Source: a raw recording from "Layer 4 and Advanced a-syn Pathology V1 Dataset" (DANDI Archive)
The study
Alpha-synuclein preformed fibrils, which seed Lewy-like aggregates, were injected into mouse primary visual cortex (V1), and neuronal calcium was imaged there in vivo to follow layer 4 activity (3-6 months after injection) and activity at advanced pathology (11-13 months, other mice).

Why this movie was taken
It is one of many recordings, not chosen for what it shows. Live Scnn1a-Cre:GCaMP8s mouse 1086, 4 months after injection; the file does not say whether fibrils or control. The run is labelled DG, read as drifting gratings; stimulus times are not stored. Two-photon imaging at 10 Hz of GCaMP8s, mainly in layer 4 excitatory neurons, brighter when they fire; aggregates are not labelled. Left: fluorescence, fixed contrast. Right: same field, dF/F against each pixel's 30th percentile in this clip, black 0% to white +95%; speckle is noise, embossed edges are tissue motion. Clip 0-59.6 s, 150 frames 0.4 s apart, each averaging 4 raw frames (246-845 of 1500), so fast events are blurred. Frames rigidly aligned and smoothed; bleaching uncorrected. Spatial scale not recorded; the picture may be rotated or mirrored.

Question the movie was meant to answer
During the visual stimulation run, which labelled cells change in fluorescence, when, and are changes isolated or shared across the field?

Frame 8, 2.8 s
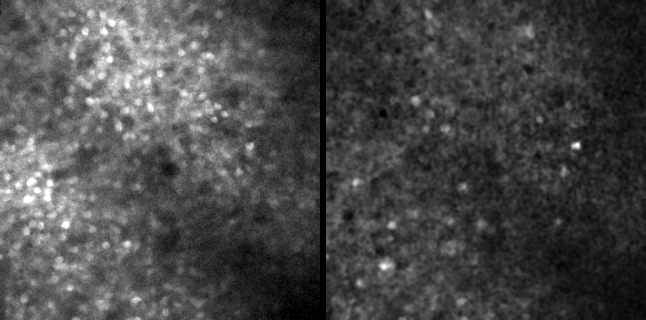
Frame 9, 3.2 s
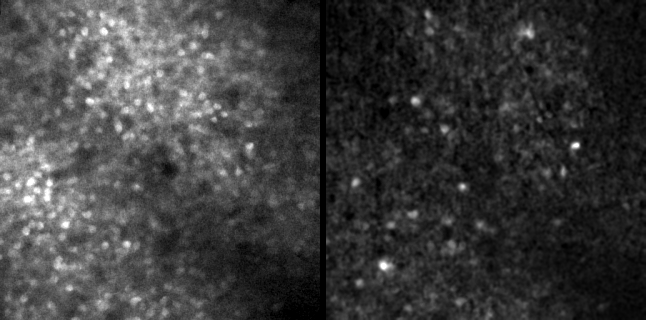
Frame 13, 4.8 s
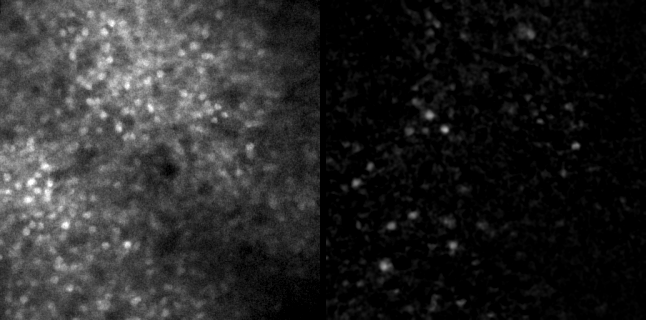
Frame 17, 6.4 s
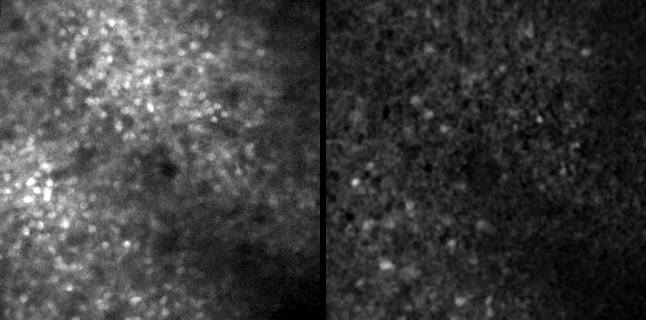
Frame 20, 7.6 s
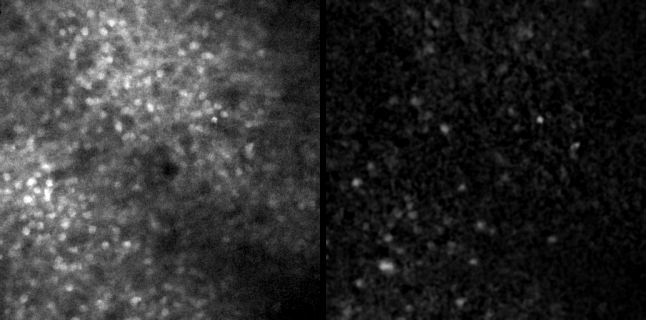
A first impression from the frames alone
Dark somata in shared rises appear to be the cells that have intense episodes at other times. The notes treat below-baseline spots as non-participating cells or motion. By position in the close-ups, several match later strong responders. The dark spot in the cluster at about 6.8, 11.2-11.6 and 14.0 s lies where the persistent neuron switches on at 18.4 s, and looks dark again at 54.4 s. The second dark spot (2.8-14.0 s) lies where one of the two cluster neurons becomes intense from 54.8 s. A dark spot at 6.4 s matches the neuron beside the dark gap seen at 54.4 s. One at 15.2 s and again at 54.0-54.4 s matches the other-patch neuron of 22.0-26.0 s. These cells may have two distinct states, nearly silent or firing strongly, and receive little of the shared drive when silent. Three simpler explanations remain. Long activity may raise the 30th-percentile baseline, although the other-patch neuron was bright for only about 4 s. These cells may be the best focused, so neuropil contaminates them least. Slow axial drift could also produce the pattern.

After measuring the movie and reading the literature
Dark cells: baseline, contrast and variability, not silence
Some neurons that look dark when the whole field brightens are strong responders at other times, but most of them brighten with their surroundings in the raw signal, and the link is about what baseline choice, cell contrast and ordinary variability would give.

Tests that could not be run come first: the full 1500 raw frames, non-rigid registration, focal position and stimulus times are unavailable. One test also went against my first explanation, below.

What is seen. The background of this layer 4 field brightens repeatedly, and a few cell-sized spots stay black in the dF/F panel. All 4 named spots lie on a later strong responder, within 0.6-1.6 px. Among 428 cells in this movie, 8 of the 20 darkest in early rises are in the top tenth later, with 2 expected. Over six movies, each tested in two halves, 76 strong responders fall in the darkest tenth against 45 expected. So the link is real but weak. The gap neuron follows its surround in most rises and is not stably dark.

What it means. The panel divides by the 30th percentile of the whole minute, so a cell active for much of it has a raised baseline and plots as zero or negative when quiet. This is clear for two of four named cells, which are positive in 6 of 6 rises against a quiet baseline. It is not enough: it does not explain the gap neuron, or the other-patch neuron at 54 s, and across 12 tests a local baseline lowers the count only from 76 to 66. Adjusting for the smaller percentage change of bright somata lowers it to 54.

The remainder does not look like silent cells. Strong responders are enriched at both extremes of raw gain, 148 in the highest tenth and 68 in the lowest, 45 expected; giving every cell the same slope and shifting its own activity in time would put about 104 in the lowest. Variability alone therefore suffices. Their median gain exceeds that of other cells in 11 of 12 tests, and in this movie only 2 of 84 strong cell-tests have gain below 0.3. Implanted weakly coupled cells were detected.

Against this reading: across movies 25 of 460 strong cell-tests have gain below 0.3, against 43 of 4220 others; the darkest 20 had lower raw gain in 12 of 12 tests; and the two cluster neurons remain below their ring in 11 of 12 rises with quiet baselines. A rare uncoupled minority is not excluded.

Untested are cause and mechanism: raw brightening includes neuropil contamination, so following the ring does not prove firing, and tuning or focal drift may matter.

The record reports none of this, and no source paper was found. The nearest opened paper, PMC5519560, already describes coherent V1 neuropil responses and somatic contamination. Nothing new is established.

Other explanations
1. Two-state cells receiving little shared drive when silent: ~7%. For: positional match 4 of 4; gain below 0.3 in 25 of 460 strong cell-tests against 43 of 4220 others (5.4% vs 1.0%); the other-patch neuron fails to follow at 54 s. Against: in main only 2 of 84 strong cell-tests have gain below 0.3; median raw gain of strong cells is higher than of others in 11 of 12 tests and gain correlates positively with peak elsewhere in 12 of 12 (0.08 to 0.49); low-tail count is below the variability null. Positive control: implanting weak slopes (0.3) in 60 strong cells turned rho from +0.33 to -0.13.
2. Contrast alone: a contributor, but contrast does not consistently predict peak (rho -0.10 to 0.27).
3. Slow axial drift: ~8% as main cause. Template correlation falls to 0.946 in main and 0.955-0.979 or so in the others by the end or lowest segment; not separable from slow activity without z data.
4. Lateral motion and noise: unlikely for recurring spots, plausible for one-off ones such as frame 79 (template correlation 0.91).
5. Orientation tuning: cells may ignore gratings they are not tuned to. Untestable, no stimulus times.
6. Active suppression: not needed; 93% of dark cell-events in main rise from the preceding trough, +10% against ring +21%.

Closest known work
PMC5519560 (opened), nearest: V1 neuropil responses to gratings are coherent over at least 200 um, more reliable than somata, with soma contamination about 0.6. Same: diffuse shared rises exceeding somatic dF/F. Differs: layer 2/3, OGB and GCaMP6s, no link to strong responders elsewhere in time.
PMC5823956 FISSA (opened): neuropil subtraction can produce negative signals. Same kind of processing effect; here it is a percentile baseline and contrast.
PMC8643497 (opened): cortical imaging after striatal fibril seeding, with neuropil correction and sliding 8th-percentile baseline; passages read do not describe dark somata.
PMC13171287 (not opened, abstract): soloists and choristers in macaque V1/V4, a continuous spectrum.
Left as new: nothing established.

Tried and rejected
My first conclusion, that baseline inflation alone explains the link, was rejected: it came from main's early half (7 to 3 of 20, 11 to 5 of 43) and did not hold across 12 tests (76 to 66). Whole-clip darkness against peak lies inside a circular-shift null in main (rho -0.09; null -0.25 to -0.02). Local darkness against peak gave 0.08 to 0.33, but both shared a denominator; with an independent one it is -0.02 to 0.21, so it is near zero rather than clearly opposite. In a check the darkest 20 by clip baseline had lower raw gain than other cells in 12 of 12 tests and higher peaks elsewhere in 10 of 12: against my reading, and the reason for a check. Lowest-gain cells are enriched too (68 vs 45). A check failed on syntax. Processing: 4-frame averaging blurs events but would not create dark spots; the percentile baseline and clipping at 0% can, as can using a 60 s excerpt (it sets the baseline). NOT RUN: all 1500 raw frames, non-rigid registration, z-position. ROIs are automatic and cells not independent; halves of one movie are not independent animals.

